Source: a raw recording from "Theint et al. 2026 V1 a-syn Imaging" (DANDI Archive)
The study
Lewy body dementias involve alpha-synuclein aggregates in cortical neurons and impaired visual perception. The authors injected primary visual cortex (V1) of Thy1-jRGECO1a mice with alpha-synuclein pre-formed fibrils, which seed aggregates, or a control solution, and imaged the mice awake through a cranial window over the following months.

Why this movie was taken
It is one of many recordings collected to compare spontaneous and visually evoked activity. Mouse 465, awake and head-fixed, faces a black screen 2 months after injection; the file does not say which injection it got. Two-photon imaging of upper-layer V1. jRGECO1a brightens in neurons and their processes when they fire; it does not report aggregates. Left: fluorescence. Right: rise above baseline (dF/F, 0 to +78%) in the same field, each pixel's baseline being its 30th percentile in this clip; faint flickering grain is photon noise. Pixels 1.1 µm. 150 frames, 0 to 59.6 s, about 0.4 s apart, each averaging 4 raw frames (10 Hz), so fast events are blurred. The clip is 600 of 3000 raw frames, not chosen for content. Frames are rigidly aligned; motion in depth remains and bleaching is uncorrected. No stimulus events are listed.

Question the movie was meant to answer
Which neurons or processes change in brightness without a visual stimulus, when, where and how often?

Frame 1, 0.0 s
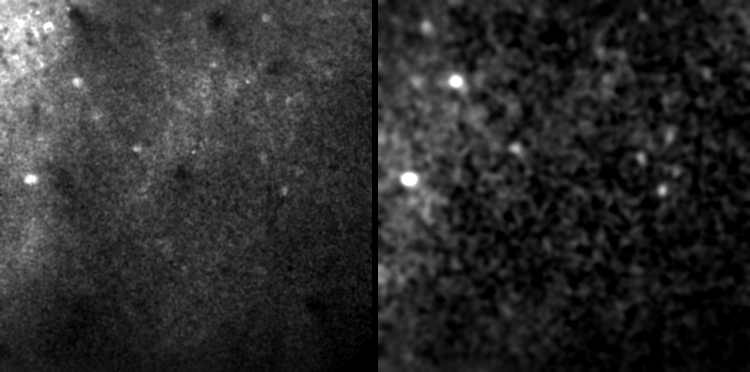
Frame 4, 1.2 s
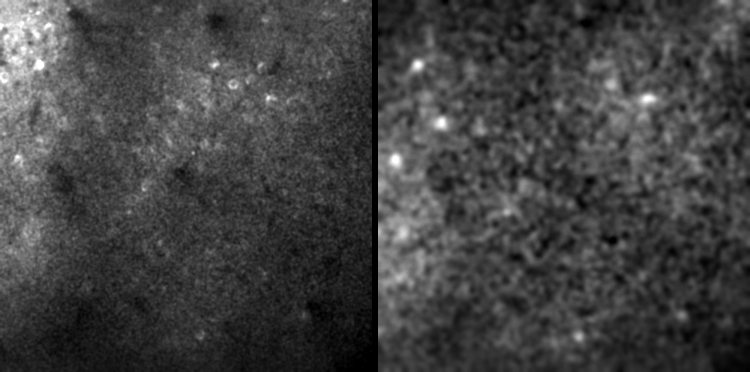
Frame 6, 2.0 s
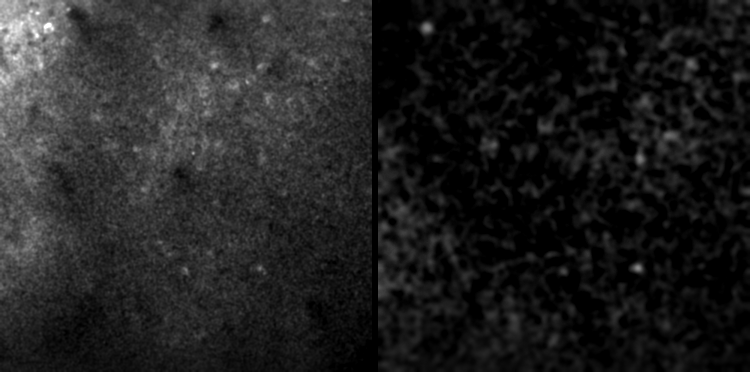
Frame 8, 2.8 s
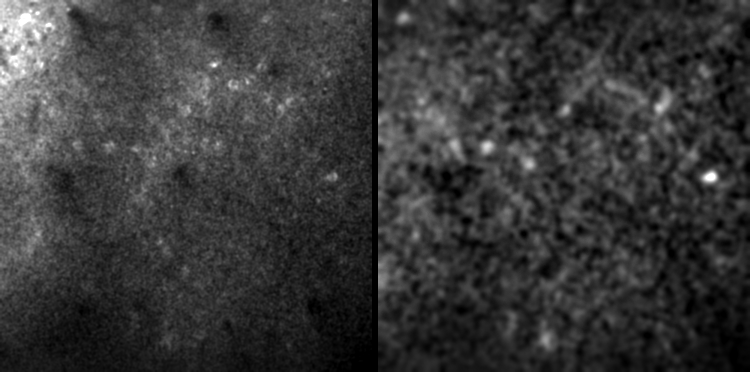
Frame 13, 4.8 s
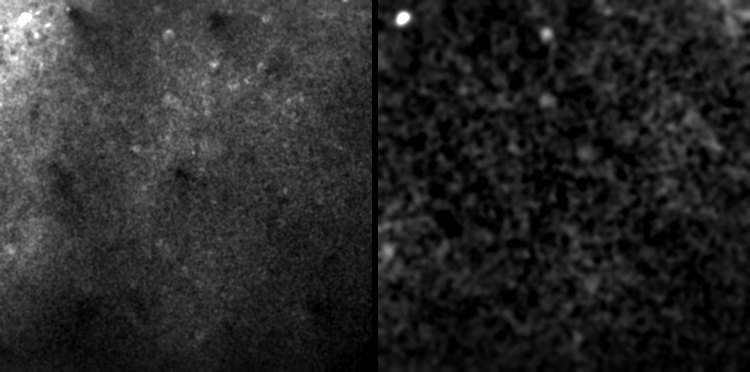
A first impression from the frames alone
A scattered set of profiles lights up together at the start and again about 23.6 s later. Seen: the soma below the patch that is among the brightest at 0.0 s is raised again at 23.6 s in the same place, both times with the same patch soma raised (weakly at 0.0 s). The patch soma and a small deep profile also appear together at 2.0 s and again at 23.6 s, and a small mid-field profile seems present at all three times. The notes tracked only the patch soma and did not recognise the shared constellation. Inference: this could be a spontaneous ensemble being reactivated. It could also be one depth excursion that repeatedly exposes the same slightly out-of-plane cells; the below-patch cell has little outline between events, and 23.6 s follows a sharp field-wide drop. The patch soma fires without its partners at 35.6 s, which favours loosely shared firing over pure refocusing. Two or three coincidences are few.

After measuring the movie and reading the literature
Three cells loosely flash together, not an ensemble
In one minute from one awake mouse, a visual-cortex cell and one or both of two small bright spots far from it brightened together in five of the six flashes tabulated for that cell, but the wider group changed each time and was not a repeating pattern.

The first reader saw scattered profiles lit at the start of the clip return 23.6 s later and suggested a reactivated ensemble.

What could not be tested comes first. There are no 10 Hz traces, z-stack or behaviour for this clip, and in the only other recording of these same cells the patch soma never fires, so its pairings have no replication; the two small profiles did not correlate with each other there.

The flashes are real. The below-patch soma and patch soma rise together at 0.0 and 23.6 s; the patch soma and a deep profile at 2.0 and 23.6 s; a mid-field profile weakly all three times. The set is not the same: the below-patch soma is silent at 2.0 s, the deep profiles at 0.0 s, and the second-brightest cell of 0.0 s is dark at 23.6 s. By event peaks, the first and last frames share two cells, the first two none.

A smaller claim survives. In five of six tabulated patch-soma events, the deep or mid-field profile is raised as well; outside the frames that suggested the idea, in two of three. The three cells' pair correlations hold in those remaining frames, while the below-patch soma's and the other deep profile's pairing with the patch soma do not.

I checked three ways this could mislead. Population activity does not explain the trio: other cells are rather quiet at 2.0, 23.6 and 35.2 s, and removing population rate leaves the correlations. My earlier opposite conclusion rested on a flawed null. Depth motion has mixed evidence: several texture measures link these frames, and with all cells excluded they are still slightly alike (p=0.04), but the key pairs are unremarkable and the correlations survive removing clean texture. Selection is serious: there are some 193 sites, other busy frames often recur in part, and this movie shows no whole-field repetition beyond chance (1 frame pair against 0.8), though the test detects 12 of 12 implanted ensembles. Three of five other movies do show an excess by at least one statistic.

Averaging to 0.4 s can merge successive firing into apparent synchrony, and the excerpt starts mid-event; neither makes the same cells recur.

The nearest known work, PMC8376248, describes recurring spontaneous ensembles in awake mouse visual cortex under a far stricter overlap rule. What remains here is a weak, ordinary example. The cause is untested, the source paper was unreadable, and with the injection unknown nothing follows about alpha-synuclein.

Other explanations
(1) Chance plus selection, about 25%. FOR: about 193 ROIs were available; frames 1 and 60 share only 2 event peaks; P-B does not survive held out; no whole-field excess in this movie; seeding on other busy frames often gives recurrences (63% of 98 seeds; 10% at p<0.05; frame 60 p=0.03, frame 1 p=0.11). AGAINST: held-out P-D2, P-M and D2-M, and r>0.37 in only 0.18% of distant ROI pairs.
(2) Depth excursion, about 12% as main cause. FOR: frame 60 has low template similarity (z -1.9); residual texture similarity 3.2, 2.1 and 1.5 z for 1/60, 1/6, 6/60; texture distance for 1/6 and 1/60 only in the 6th and 19th percentile; component 3 extreme at 60, 89, 90, component 6 negative at 1, 6, 60, 70, 89; removing those components cut P-D2 from 0.47 to 0.26-0.32 and P-M to about 0.15; B and D1 at frame 60 last one frame. With all ROIs and sites excluded widely, the six joint frames are still slightly more alike than random frames (p=0.04). D2 and M are small and so more focus-sensitive (PMC7318612). AGAINST: in that stricter test the pairs 1/6, 1/60 and 6/60 rank only 62nd-70th percentile (neighbouring frames 97th), and correlations persist after removing the clean texture (P-D2 0.41, P-M 0.34, D2-M 0.44), so the earlier components probably carried the cells' own signal; broad-brightness distance 1/60 is 99th percentile; decays follow calcium; partners change.
(3) A specific ensemble replayed as a set, about 3%: the membership differs at all three frames.
(4) Processing: saturation 0.05%; rises visible in raw-panel crops. Averaging 4 frames widens coincidence to 0.4 s and hides order within it, so it can make successive firing look simultaneous. The clip starts mid-event (raw frame 275), so frame 1 has no onset; the 600-frame excerpt limits counts. These could create apparent synchrony but not the same cells recurring.

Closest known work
Nearest: PMC8376248 (passages opened), long-term stability of cortical ensembles. Same: awake mouse visual cortex, two-photon, spontaneous recurring co-activity, circular-shift surrogates. Differs: GCaMP6, 5-minute sessions, weeks of tracking, clustering only of vectors with Jaccard above 2/3 (frames 1 and 60 here: 3/11). Left as new: only one weak example with jRGECO1a, in a mouse of unknown injection.
PMC8643497 (passages opened): fibril-seeded mice, layer 2/3 somatosensory cortex; pairwise correlations unchanged when stationary, raised when whisking. Differs in area, seeding site, indicator.
PMC7318612 (passages opened): z-motion barely alters somata and strongly alters small profiles; the depth rival.
PMC6181368 (passages opened): Thy1-jRGECO1a mean half-decay 110-180 ms, so one-frame events are compatible with firing.

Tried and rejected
The rate-preserving null of a check is rejected: it broke up multi-frame transients and inflated the expected count; a check replaces it (event peaks, at least 10 frames apart within an ROI). First texture components contained activity and are kept only as evidence reported for depth. Per-cell numbers from the 1-month movie (texture correlation 0.36) discarded. First P match in rec_16236051 used a window cut by the image edge, redone. The five-site shift test found implanted events in only 12% of trials at p<0.01, so its negatives mean little.

